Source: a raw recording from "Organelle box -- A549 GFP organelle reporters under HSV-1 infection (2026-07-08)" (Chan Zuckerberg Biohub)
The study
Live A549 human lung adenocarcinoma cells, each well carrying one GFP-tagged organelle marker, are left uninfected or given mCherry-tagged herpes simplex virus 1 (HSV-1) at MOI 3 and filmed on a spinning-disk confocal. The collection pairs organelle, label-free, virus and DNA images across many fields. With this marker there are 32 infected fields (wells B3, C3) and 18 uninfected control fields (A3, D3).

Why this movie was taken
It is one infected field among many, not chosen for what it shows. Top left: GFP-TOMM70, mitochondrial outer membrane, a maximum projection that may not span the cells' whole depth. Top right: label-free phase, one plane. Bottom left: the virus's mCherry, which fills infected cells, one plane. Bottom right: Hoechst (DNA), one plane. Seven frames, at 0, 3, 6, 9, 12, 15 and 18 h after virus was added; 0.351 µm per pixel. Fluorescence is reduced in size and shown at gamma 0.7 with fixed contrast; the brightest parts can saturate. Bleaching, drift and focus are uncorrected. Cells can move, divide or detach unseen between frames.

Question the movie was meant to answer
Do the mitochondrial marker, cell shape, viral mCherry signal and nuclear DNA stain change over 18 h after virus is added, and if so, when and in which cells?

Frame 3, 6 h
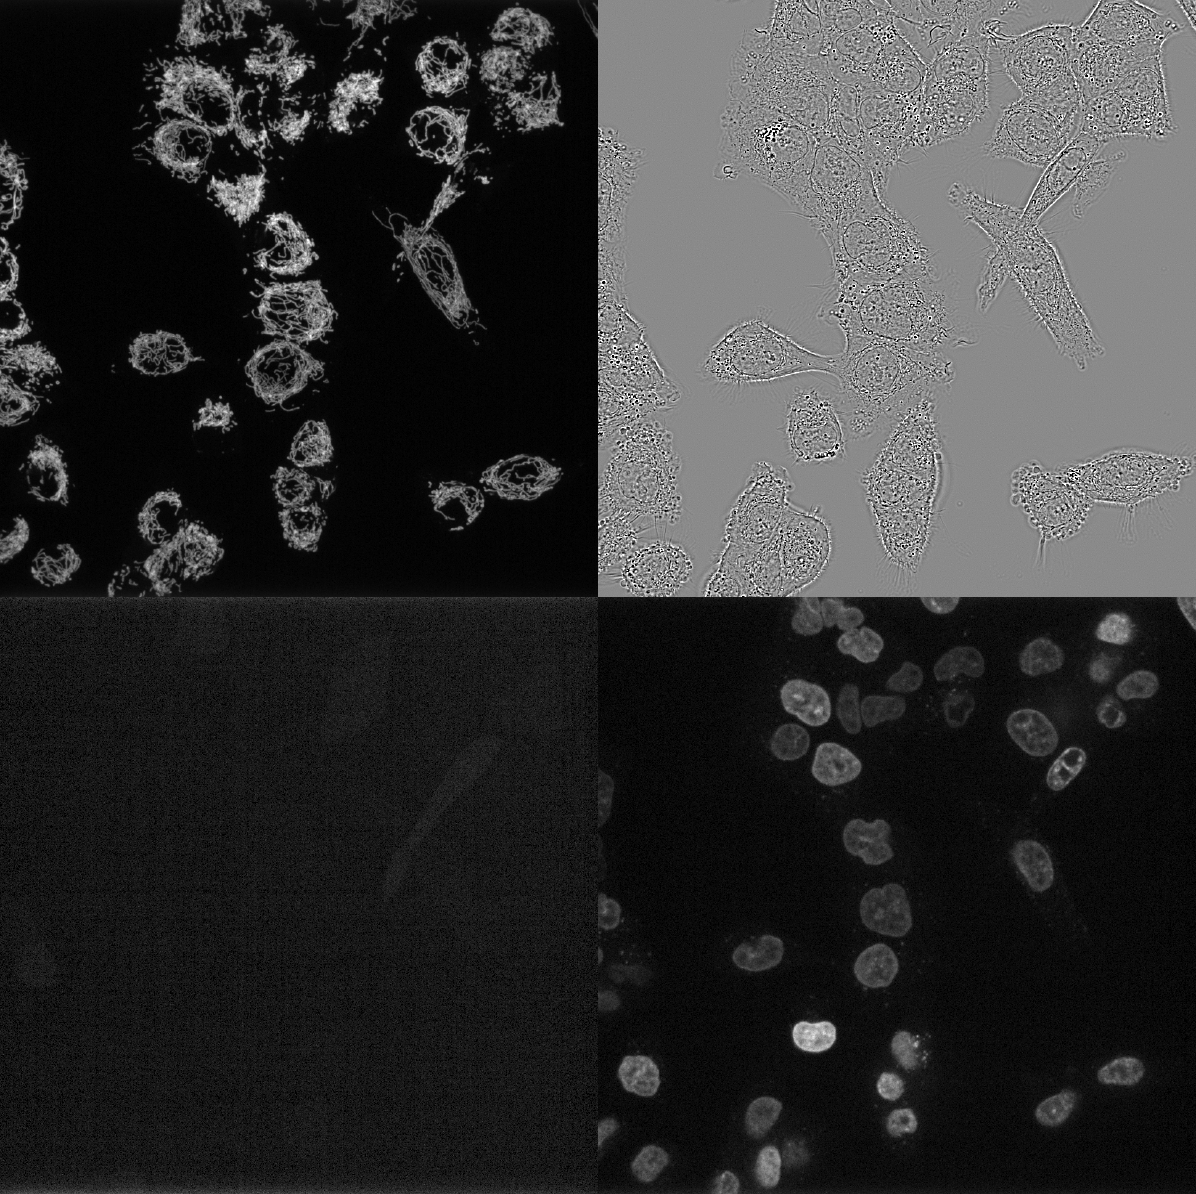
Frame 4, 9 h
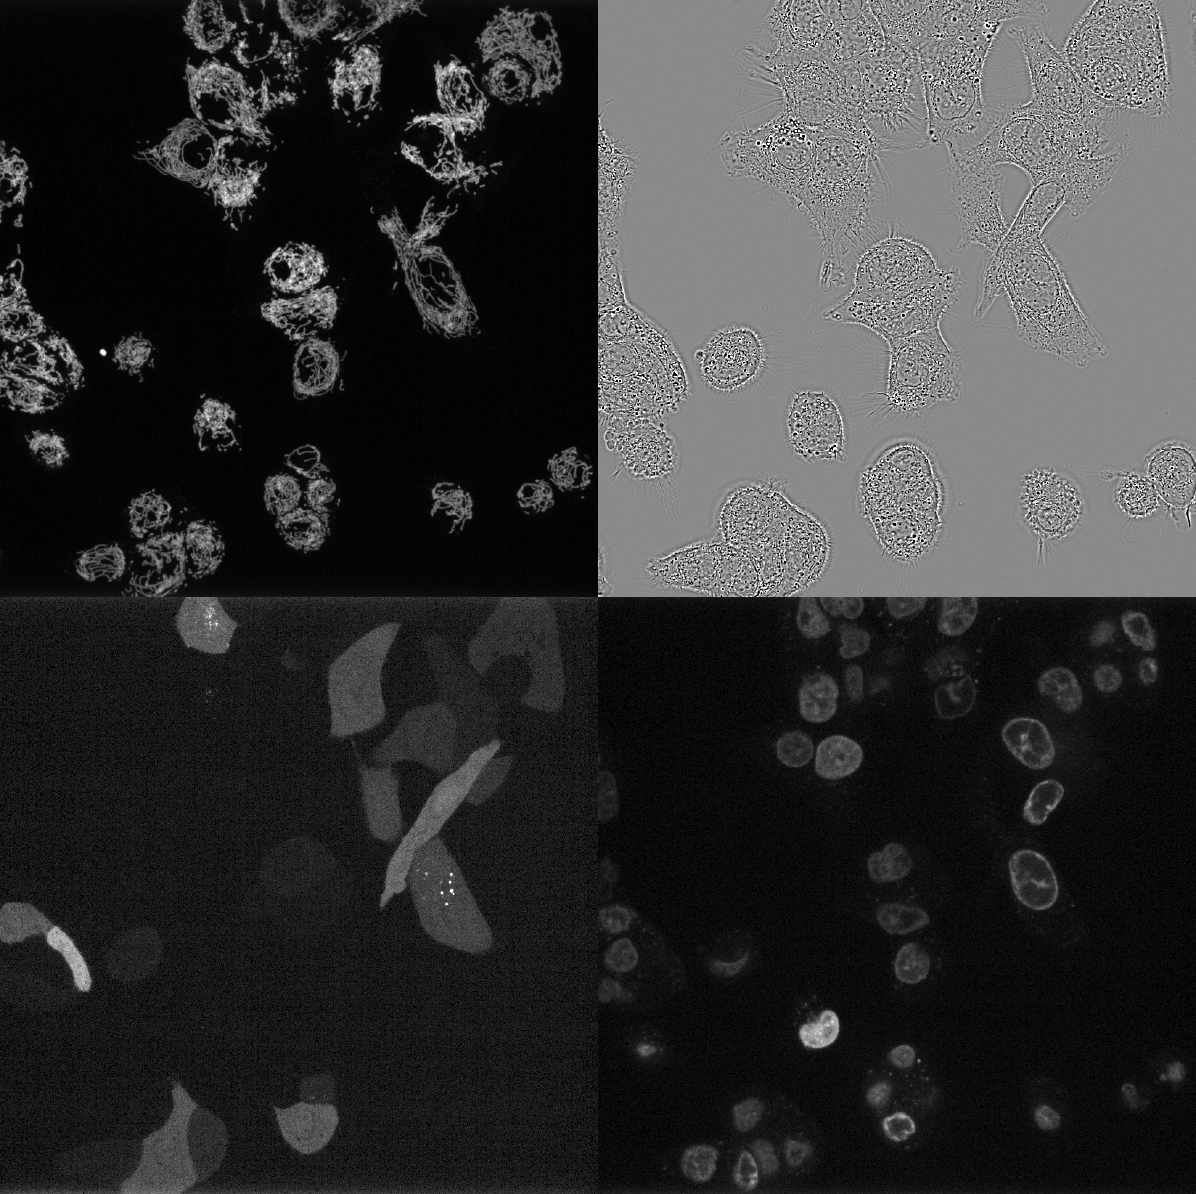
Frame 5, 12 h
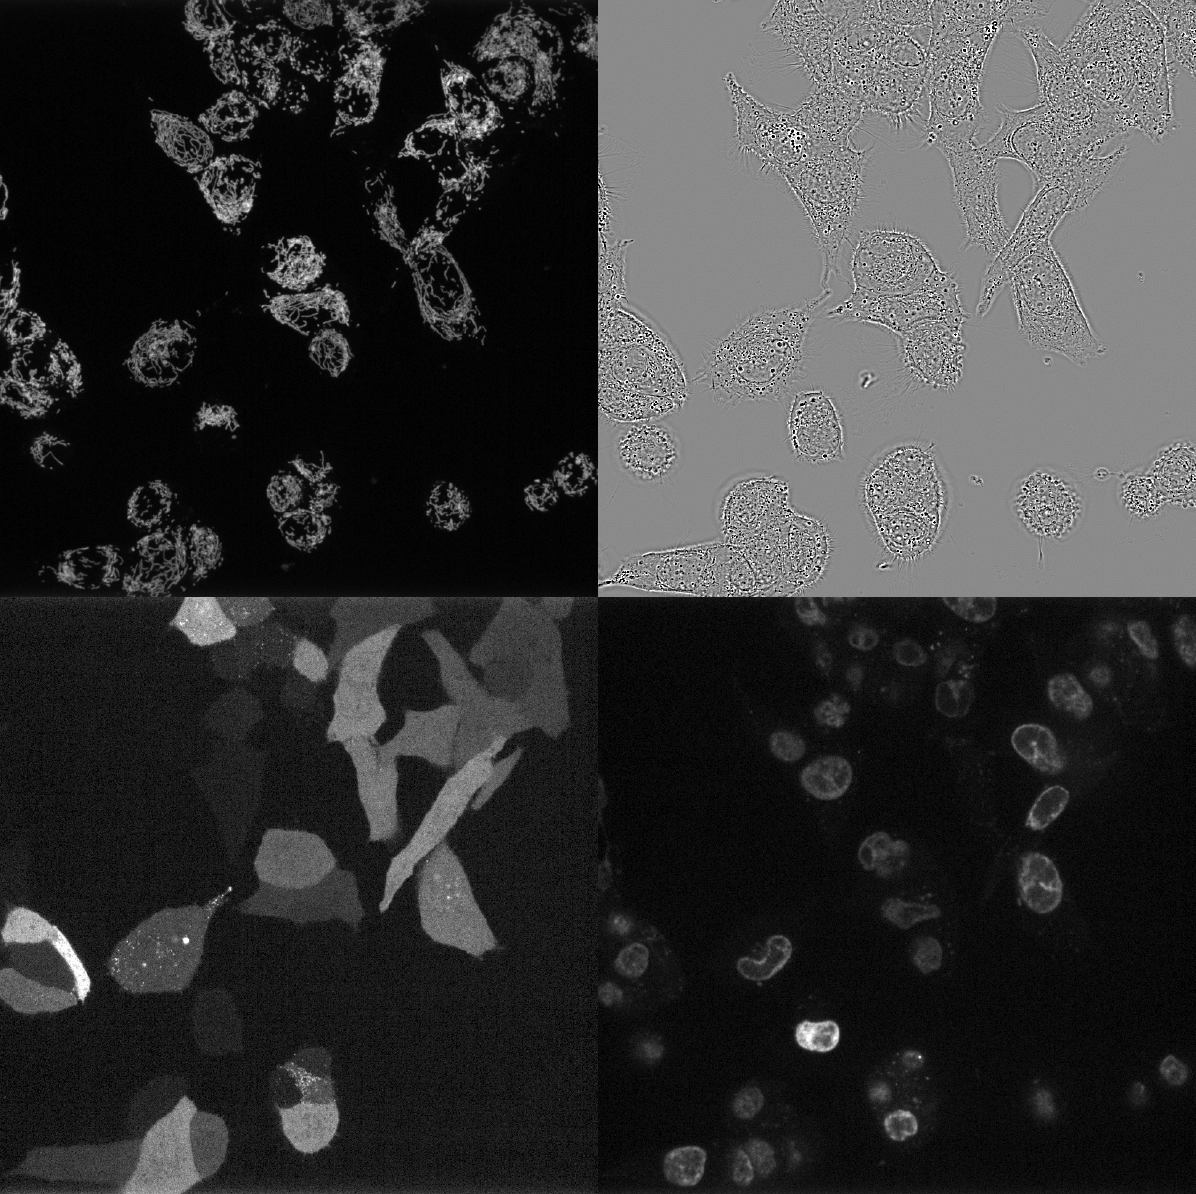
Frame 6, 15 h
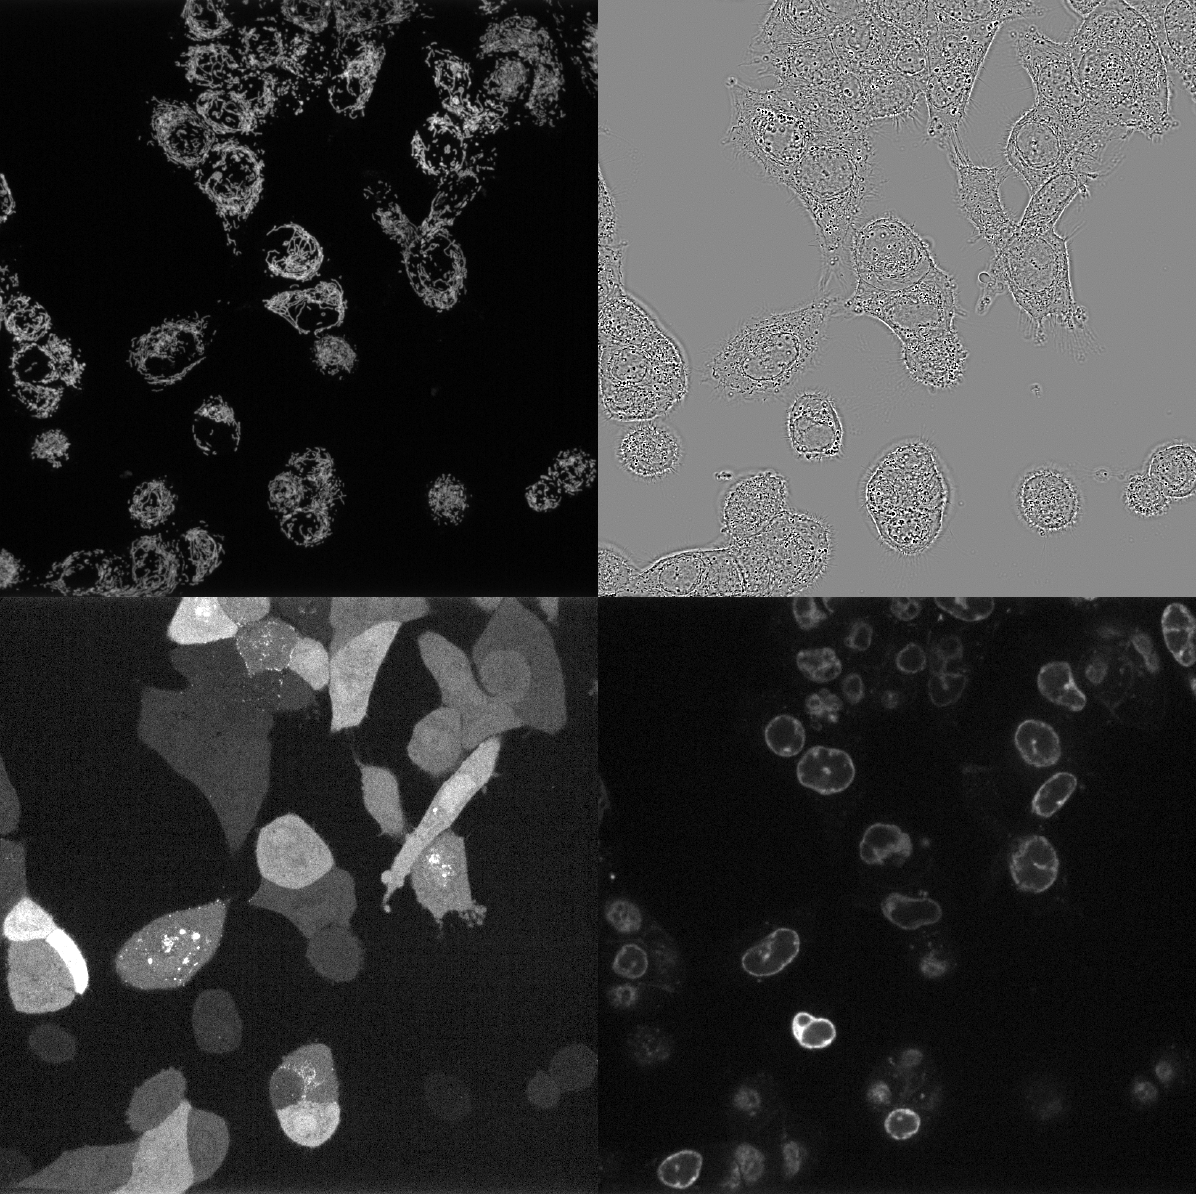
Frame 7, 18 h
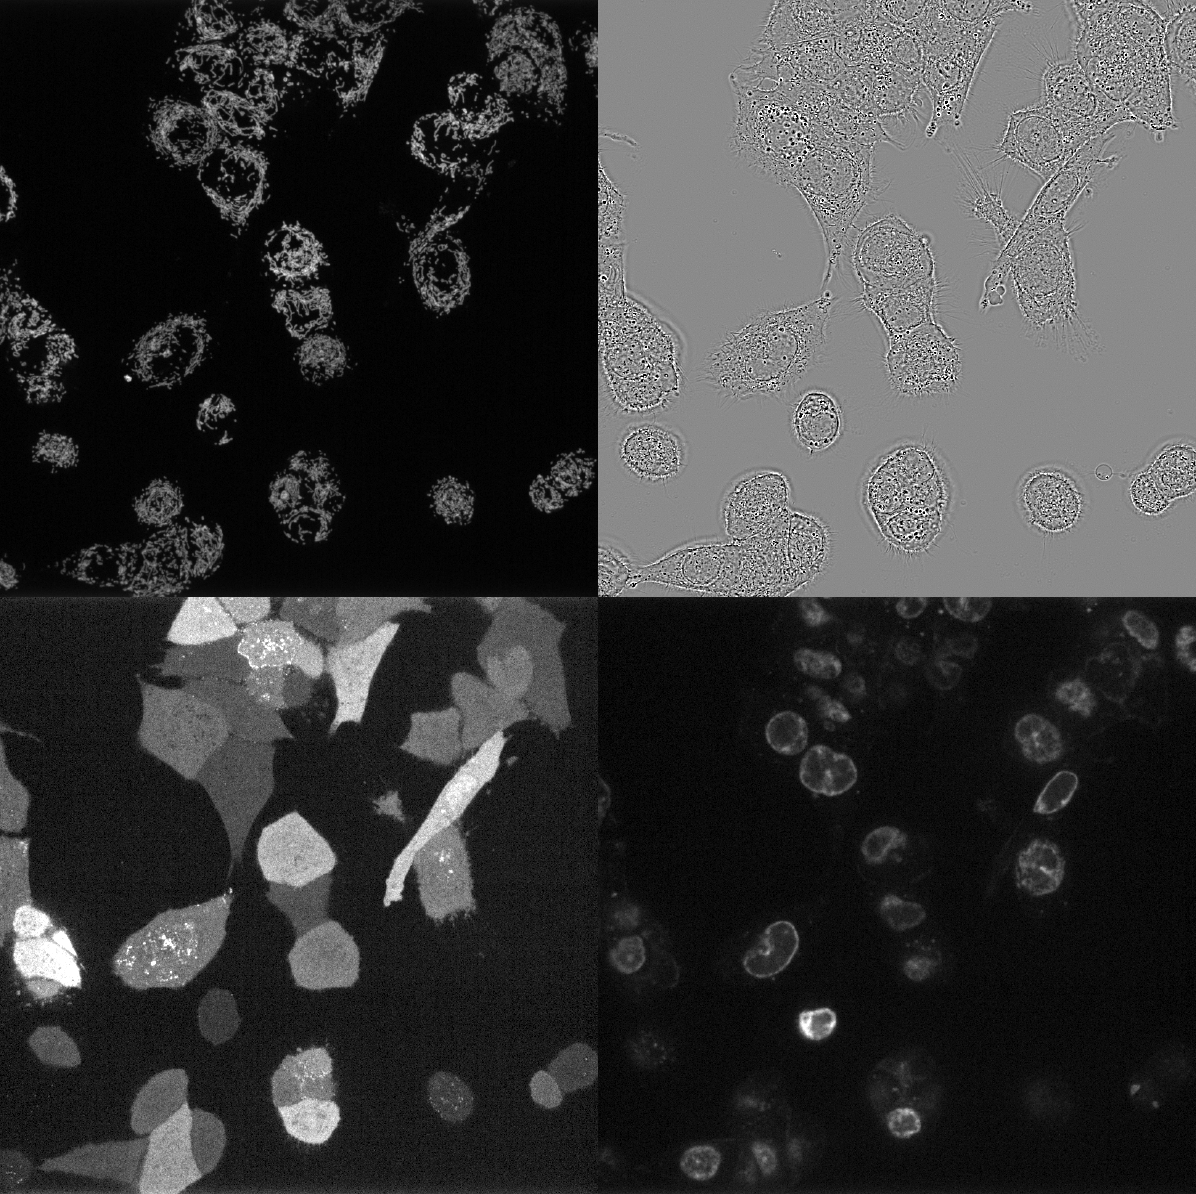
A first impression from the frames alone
The last cell of the trio to turn on overtakes its earlier neighbour, which plateaus at low mCherry. Seen: the middle cell is positive by 12 h and changes little to 18 h. The lowest cell is near background at 12 h and the dimmest of the three at 15 h, but visibly brighter than the middle cell by 18 h. The top cell remains brightest. Onset time therefore does not set accumulation rate even among touching cells. Inference: differing genome dose, a restricted infection, host shutoff or antiviral state in the middle cell. Shape is a rival explanation, because a flat cell, or one lying under its neighbour, fills less of a single optical section.

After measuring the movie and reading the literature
A late-lighting infected cell outshines its earlier neighbour
In three touching herpes-infected cells, the last cell to make the virus's red protein became about twice as bright, in one optical slice, as a neighbour that started earlier; this happened in only about one in six neighbour pairs, and such cell-to-cell differences are already well described.

The test that matters most, mCherry summed through each cell's thickness, cannot be run: the archive keeps one mCherry slice. What follows is in-plane brightness.

Three touching A549 cells light up in order. The top cell leads throughout. The middle cell, faintly positive at 9 h, reads 0.082, 0.139 and 0.162 at 12, 15 and 18 h; the lowest reads 0.004, 0.101 and 0.289. The lowest is 0.72 of the middle at 15 h and 1.87 times it at 18 h, at every spot sampled and every gamma tried, without saturation. The overtaking is real in this plane. The plateau is overstated: the middle cell rose 1.7-fold from 12 to 15 h and is nearly flat only in the last interval.

A single slice could exaggerate or partly create this. Between 15 and 18 h the middle cell's footprint shrank from 509 to 300 um2 and the lowest cell's grew from 310 to 461 um2. Contraction should not dim a filled cell, but overlap or a change of height is not excluded. Max projection is not involved, since mCherry is not projected.

How general is it? Among 35 hand-followed touching pairs in four infected fields, 29 kept their order from 12 to 18 h and 6 switched by at least 1.2-fold each way; one of those began nearly level, leaving 5. Only 2 of 35 switched in the last interval. Pairs were not chosen blind and come from two wells. So onset usually predicts later rank; it does not fix it. Automated rank correlations say the same in three of four fields. Controls show no signal.

The proposed early restriction of the middle cell fares poorly. By 15 h its nuclear centre is empty of Hoechst (core/rim 0.34), while the overtaking cell's nucleus is not hollow (1.28) but is blurred. It looks advanced, with little reporter, perhaps slowing late. Genome dose is plausible and untested, as are shutoff and antiviral state. No division is seen, at 3 h spacing.

The general claim is in print. PMC5671993 says onset is not always indicative of expression level, though correlated. PMC5676043 measured lag and slope as separate variable traits, with about 10% of cells slowing or stopping. PMC5161387 found relative brightness mostly kept, blamed some switching on lost focus and tied brightness to genome number. What remains new is a single example in touching A549 cells with a nuclear stain; a hollow nucleus with low reporter is a lead, not a finding.

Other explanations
Percentages are for main cause unless stated.
1. Shape, focus or overlap: about 25%, likely a contributor. For: in exactly 15-18 h the lowest cell's footprint grew, its nucleus is blurred and the middle cell's footprint shrank; PMC5161387 blames loss of focus for some rank changes. Against: intensity inside a filled cell in a confocal slice should depend little on height if the cell spans the section (inference); contraction should not dim a cell. Not testable without an mCherry stack.
2. Early restriction or antiviral state in the middle cell: about 5-10%. Against: its Hoechst centre is empty with DNA at the rim by 15 h, a known sign of advanced replication. Late restriction remains open; no marker.
3. Late shutoff, exhaustion or dying of the middle cell: about 25% as a contributor, compatible with the main explanation. For: advanced nucleus, contraction, plateau. Against: the top cell started earlier and still rose 1.26-fold.
4. Division halting expression, as in PMC5676043: under 5%. No extra nucleus or daughter seen, though frames are 3 h apart.
5. Later infection of the lowest cell by spread: cannot tell; would explain its lag, not its rate.
6. Saturation, gamma, bleed-through, bleaching: under 3%. No saturated pixels, same reversal at every gamma, scattered light would brighten the middle cell, and all share each exposure.

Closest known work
Nearest: PMC5671993 (opened), mCherry HSV-1 at MOI 5, onset differing by over 3 h; it states that onset 'is not always indicative of the levels of expression', though the two correlate. That is the claim, and matches 29 of 35 kept and 6 of 35 switched here. Different: first 10 h, isolated traces rather than touching pairs.
PMC5161387 (opened): Vero cells with fluorescent HSV-1 followed 16-18 h; relative brightness mostly maintained (under 10% move between lowest and highest groups from 4 to 16 h at MOI 100; less distinct at MOI 10); brightness correlates with number of replicating genomes (r about 0.5-0.57).
PMC5676043 (opened): lag 5 +/- 1.7 h, slope CV 0.74, about 10% slow or stop, largely explained by division; H1299, 12 h.
PMC10901367 (opened): dose changes onset in neurons. PMC7948757 (opened): infection stages co-occur among cells; host chromatin displaced to the rim.
Abstract only: PMC6570482, PMC5378911, PMC6832731.
Left as new: only a measured example among touching A549 cells with a nuclear stain.

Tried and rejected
Automated segmentation split the middle cell at 15 h and so missed the reversal under test; its pair and reversal counts are not used. It also led me at first to reject C3_0; a hand count found a real case there, f-g, 7.67, 1.67, 0.76.
The hand count does recover the visible case. I chose the pairs myself, not blind, among cells I could follow, fields share two wells, and pairs share cells, so no confidence interval is claimed. Pair R-S flagged only because its 12 h disc missed the spindle cell; dropped. Cell k in C3_11 at 18 h (0.054) is probably a missed disc; its pair does not switch. The B3_4 punctate cell was excluded: disc missed at 18 h and two cells overlap. B3_4 pairs r-p and r-rt narrowly reverse (0.87, 0.88), under the 1.2-fold threshold, and are not counted.
Phase cross-correlation drift gave inconsistent shifts; cells were followed by eye. Thickness could not be measured.

